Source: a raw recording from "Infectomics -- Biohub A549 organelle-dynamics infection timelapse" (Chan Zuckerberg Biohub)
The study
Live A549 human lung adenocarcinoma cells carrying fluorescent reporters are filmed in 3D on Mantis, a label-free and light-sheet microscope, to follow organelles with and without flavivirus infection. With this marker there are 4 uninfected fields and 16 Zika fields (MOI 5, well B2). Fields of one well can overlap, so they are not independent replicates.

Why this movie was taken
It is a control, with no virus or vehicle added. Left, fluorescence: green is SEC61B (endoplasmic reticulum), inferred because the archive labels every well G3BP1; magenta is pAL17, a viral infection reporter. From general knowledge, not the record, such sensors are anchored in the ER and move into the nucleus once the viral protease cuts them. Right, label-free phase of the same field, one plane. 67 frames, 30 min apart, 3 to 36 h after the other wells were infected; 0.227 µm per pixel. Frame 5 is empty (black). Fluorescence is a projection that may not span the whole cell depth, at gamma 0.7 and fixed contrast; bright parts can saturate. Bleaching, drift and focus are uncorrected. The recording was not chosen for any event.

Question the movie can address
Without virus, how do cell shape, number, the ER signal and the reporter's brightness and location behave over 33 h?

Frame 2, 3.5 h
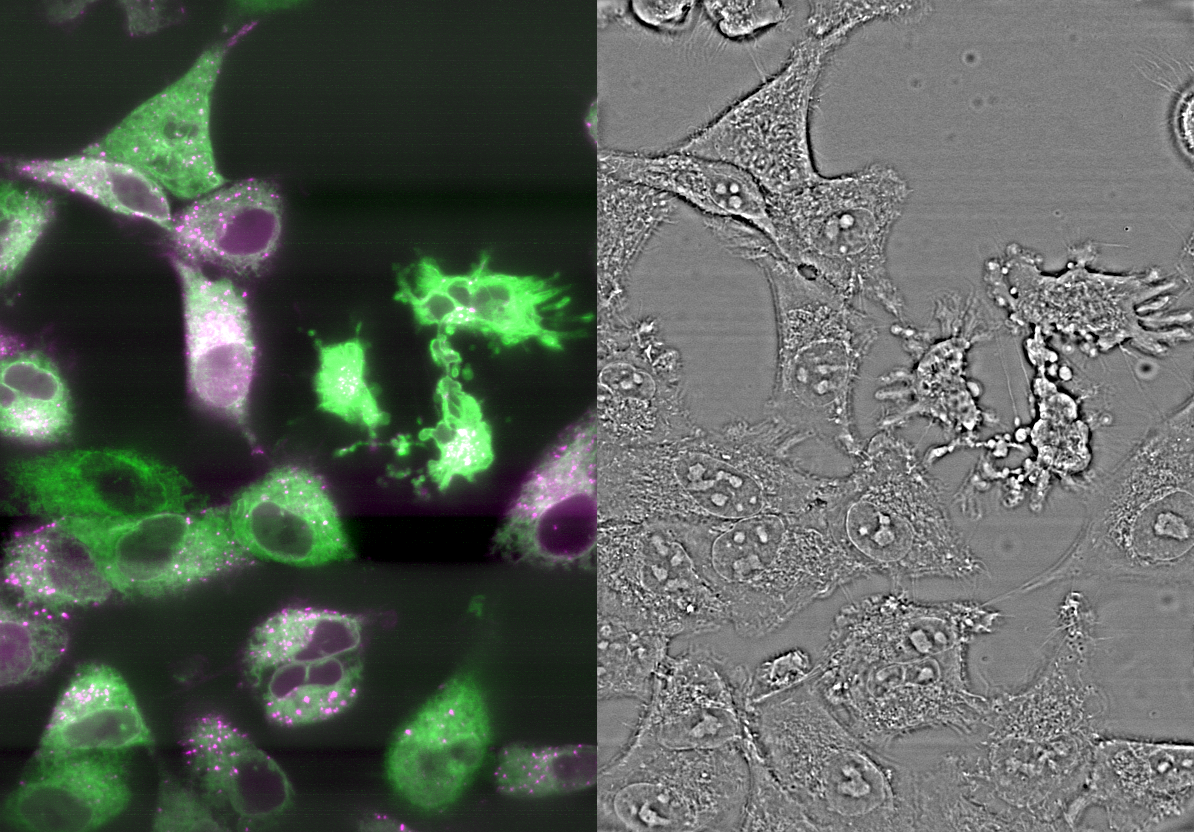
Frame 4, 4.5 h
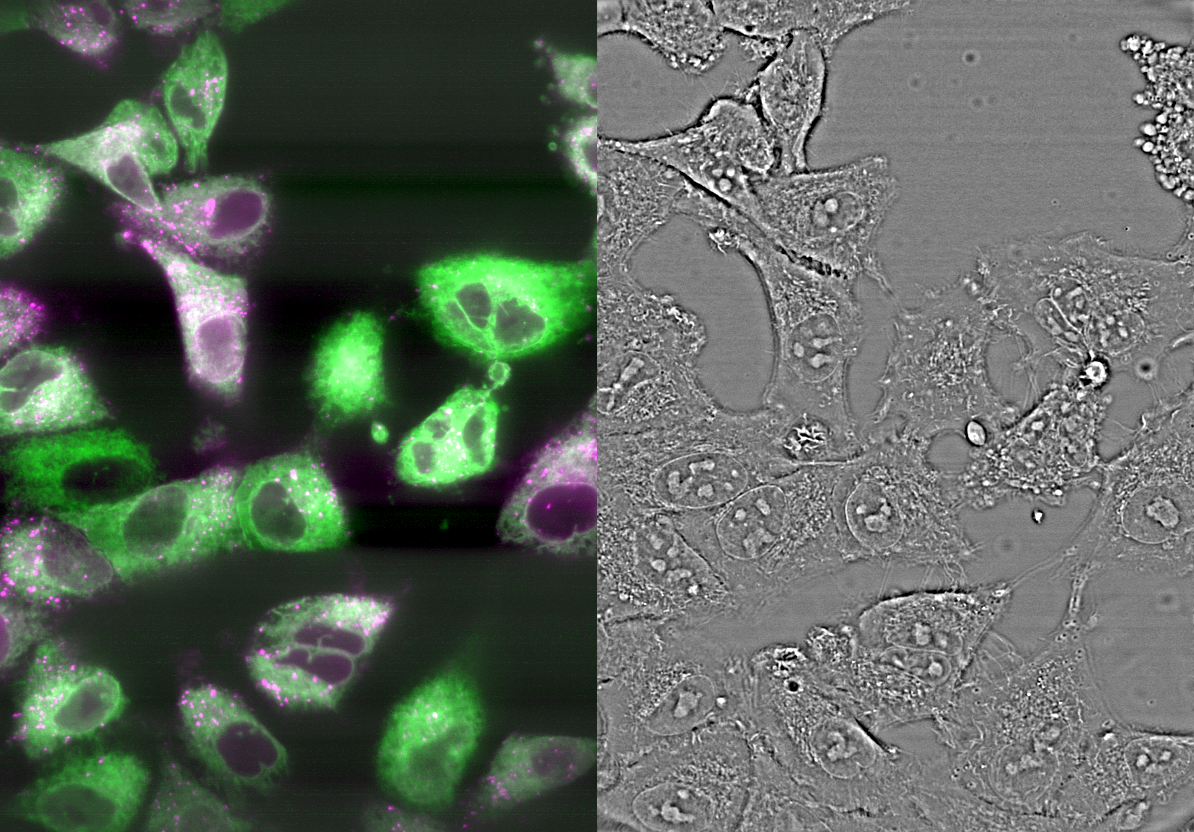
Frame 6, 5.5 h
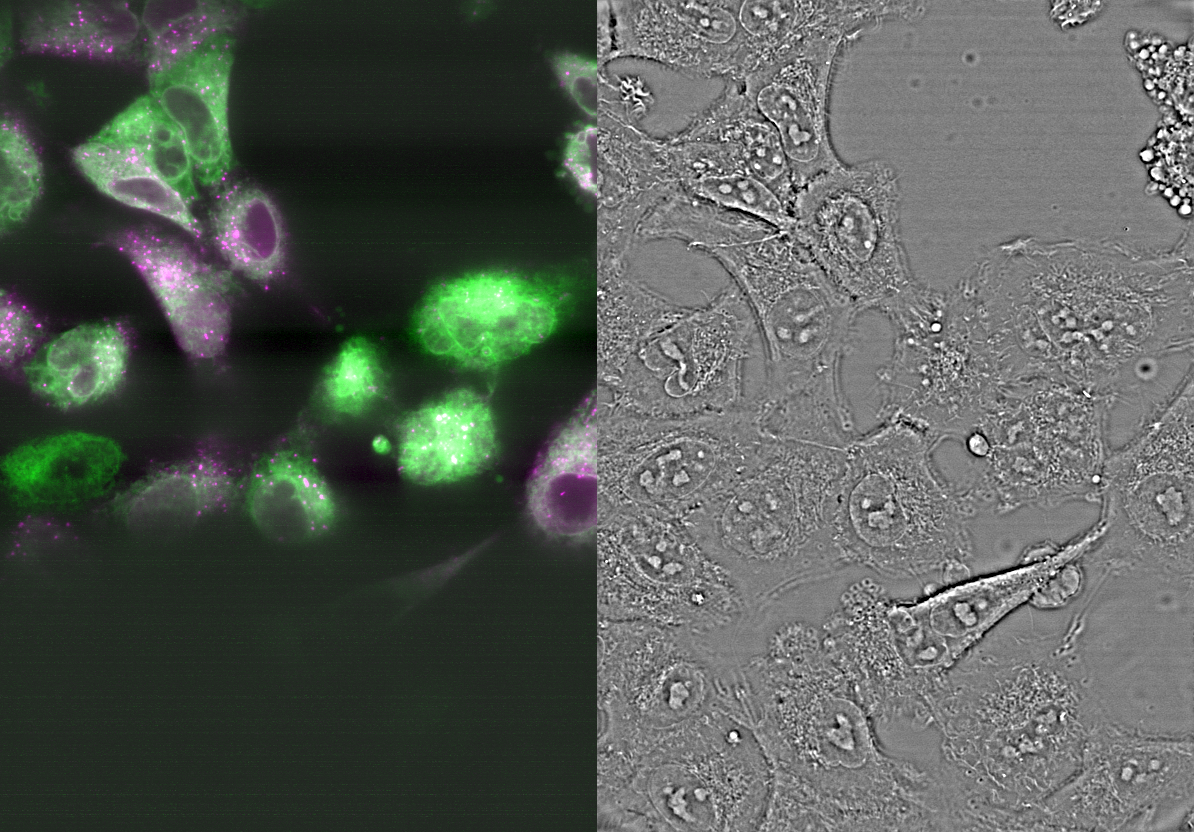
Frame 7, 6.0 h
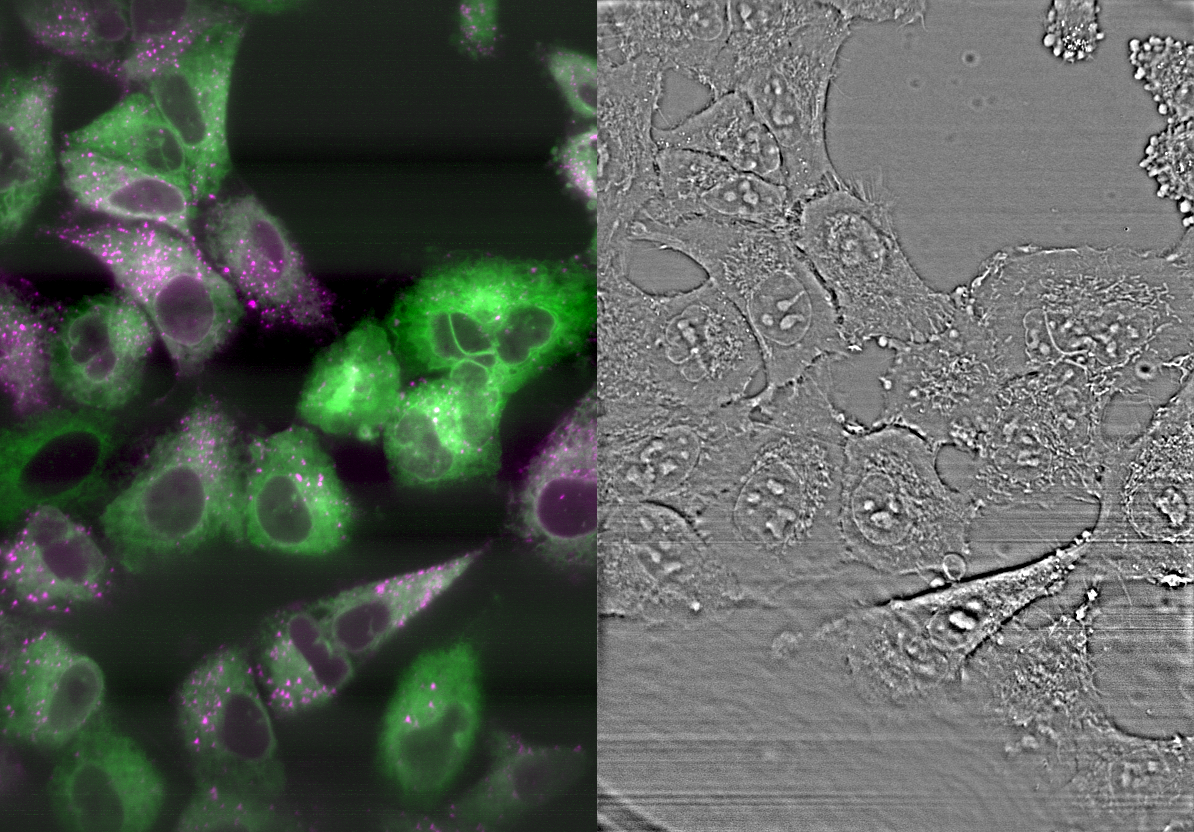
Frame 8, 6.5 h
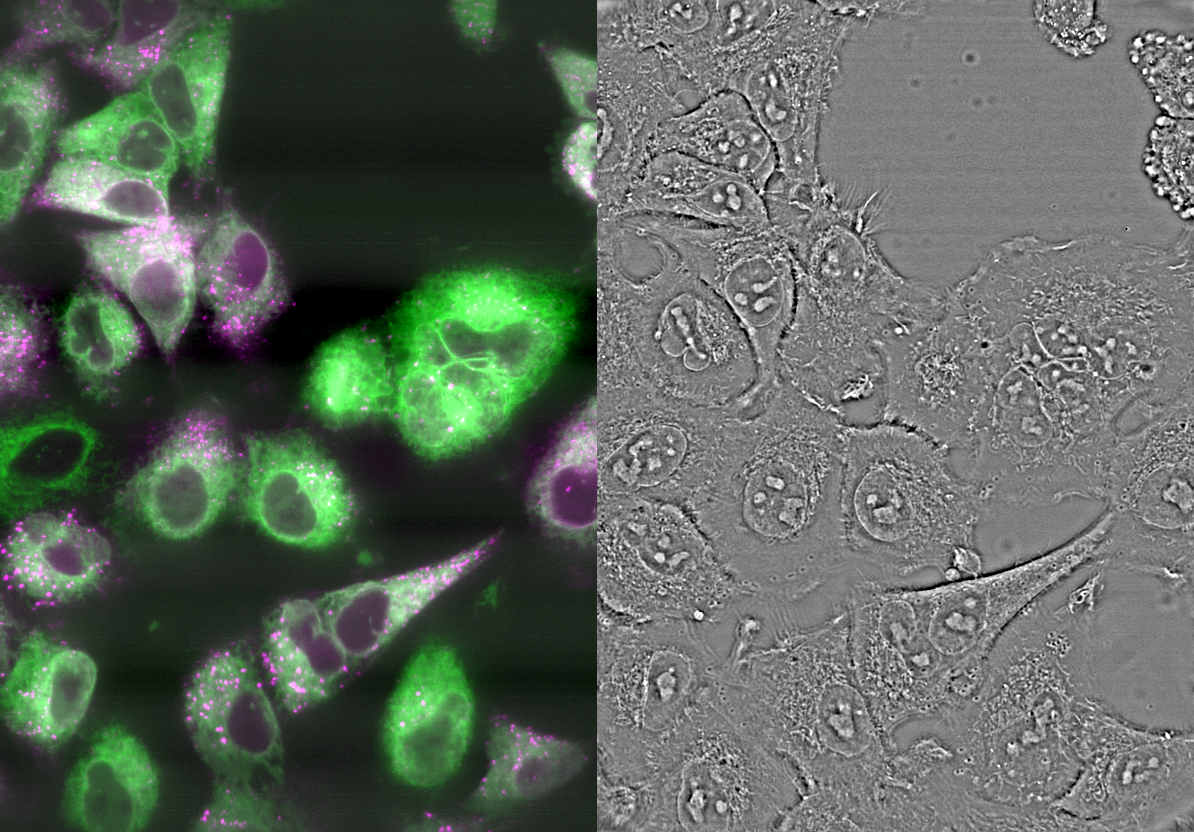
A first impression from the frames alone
A product with no visible nucleus stays spread for about 23 h, then fragments within one 30-min interval. Seen: one of three products formed at 3.5 h never shows an ER-rimmed nucleus in SEC61B or nucleoli in phase. It respreads and is still flat and ER-filled at 26.0 h. At 26.5 h it is a cluster of SEC61B-rich blebs, while adjoining cells look unaffected. Established: enucleated cytoplasts can survive for hours to days and can show apoptosis-like death. Inference: a stable adhesive state followed by a sharp switch suggests a threshold, such as loss of a short-lived survival protein, rather than gradual decay. Here the cell made its own cytoplast during division, without drug or surgery, so its lifetime can be compared with nucleated products of the same parent.

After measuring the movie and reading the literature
A nucleus-free daughter lives 23 hours, then collapses
When an uninfected lung cancer cell split abnormally into three, one piece with no visible nucleus stayed attached for about 23 hours and then broke into blebs within half an hour, whereas the one similar piece found in another field was still intact after about 25 hours.

Untested first: there is no DNA label, caspase or membrane dye, or z-stack, so 'without a nucleus' and 'apoptosis-like' are judgements from ER signal and phase.

In this uninfected field a rounded A549 cell split at 3.5 h into three pieces. Two carried ER-rimmed nuclei and rejoined by about 7 h into one multinucleate giant cell. The third showed no nuclear outline and no nucleoli and stayed separate. The giant neighbour is thus a true sister and a useful control.

In this movie the darkest nucleus-sized patch in the fragment stays at 0.52-0.89 of its own ER signal, against 0.16-0.27 at neighbouring nuclei. Early frames are saturated, and the projection could hide a micronucleus.

The fragment stayed spread for 22-23 h. Between 26.0 and 26.5 h it became a cluster of blebs: phase contrast rose from 46 to 71 and later 81, while the sister and a distant area did not change and the field moved only 1.3 px. It then rounded into a dim remnant that remained to 36 h. The first reader's observation is right, and it is no imaging artefact.

The interpretation as a stable state ended by a threshold is not established. By eye, the ER formed bright bodies from about 8.5 h and later rings, so the state was not static. The measurements are less clear: area fell from 459 to 248 um2 but rebounded to 377 on the way, ER signal shows no steady fall after frame 26, a condensation index has no trend, and the sister dimmed too. Sudden blebbing is normal once apoptosis starts.

A second product with no visible nucleus turned up in another uninfected field, from a division at 10-11 h. Its ER signal fell about 80% while its field lost 9%, yet it was intact at 36 h, at least 25 h later. There the darkness test was uninformative, so its lack of a nucleus rests on inspection. Collapse is therefore 1 of 2, and a common 23-h lifetime is disfavoured. Two fragments from one well give no rate and no cause; damage from the abnormal division or pushing by a neighbour remain possible.

The record mentions none of this. The nearest work I opened is on blebbisomes, anucleate bodies that can die by apoptosis; rejoining of two out of three daughters is known in lung cancer cells. What is left is a day-long course of a fragment born in an untreated division beside its nucleated sister: a new case of a known kind. The archive's z-stack and virtual nuclear stain are the next check.

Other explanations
1. Nucleus missed outside the projection or plane (about 12%; micronucleus only, about 15%). For: projection may not span the cell; early saturation; pale compartments late; darkness test uninformative in the second field. Against: about 23 h flat with neighbours' nuclei plain; no nucleoli; darkness ratio far from nuclei in the main movie.
2. Mechanical disturbance as trigger or contributor (about 20%). For: the left neighbour divided around frames 39-43 and its daughter lay against the fragment; another elongated cell arrives at frames 47-50. Against: the fragment stayed intact for hours after that division; giant sister untouched.
3. Damage from the abnormal division rather than lack of a nucleus (about 30%). For: second fragment did not die. Against: the nucleated sister from the same mitosis survives to 36 h. One pair cannot decide.
4. Phototoxicity (below 10%). Against: a coarse search every fourth frame of four uninfected fields flagged only the frame-3 division products and this collapse (frame 51), besides one unrecorded phase frame. It misses brief or milder deaths.
5. Focus, drift, stage or splice artefact producing the collapse: excluded by a check.

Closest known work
Nearest: PMC11906356 (opened at passages), Blebbisomes, Nat Cell Biol 2025: nucleus-free, organelle-rich bodies up to 20 um from normal and cancer cells; staurosporine and raptinal raise their death and the authors say they can undergo apoptosis. Same: an anucleate body with organelles that can die like a cell. Different: released by retraction and constantly blebbing; ours comes from cytokinesis, is spread and quiet for about 23 h, and dies undrugged. Left as new: the origin in an untreated division and the day-long course beside a nucleated sister.
PMC3071733 (opened at passages), chrysotile in lung cancer cells: tripolar mitosis in which two of three daughters fuse. Same: topology of the parent division. Different: asbestos-treated, short imaging; no anucleate product in the passages read.
PMC13267767 (opened at passages), HCT116 after genome doubling: drastic chromosome loss in multipolar division goes with daughter death. Different: nucleated daughters measured by H2B; no anucleate case in the passages read.
PMC7500557 (opened, word search found no survival data): mass-enucleated cytoplasts, mechanics. PMC9957731 (opened, no match for anucleate terms). PMC2010838 and PMC12341899: abstracts only.
From memory, not found by search: 1994 work on apoptosis without a nucleus and engineered enucleated cells reported to survive up to about 3 days.

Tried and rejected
Against my reading: (a) the darkness test failed to separate fragment from control points in field_A_2_000001, so absence of a nucleus there rests on inspection; (b) the percentile index does not confirm ER condensation, and area and summed ER signal rebound around frames 32-36; (c) the sister's ER signal fell too; (d) the slow rise in phase texture is shared by a distant area; (e) the second fragment did not collapse.
Other: a speckled product in field_B_2_003003 proved a normal division with two nuclei; a long-lived sphere in field_B_2_000000 stayed round after a long mitosis and is too tall to judge. Watershed masks of the second fragment were ragged, so a fixed disc was used. A faint concentric ring with granular centre in that fragment (frames 20-25) is unexplained.
Not run: ER bodies in nucleated cells; full-frame census of divisions and deaths; z-stack and virtual nuclear stain (not available).
Display and excerpting: gamma and saturation affect early intensities (lower bounds); the projection could hide a small nucleus, and blurs ER bodies and rings; frames are 30 min apart, so the collapse may have taken anything up to 30 min. None of these could make the blebbing, which is in both channels.

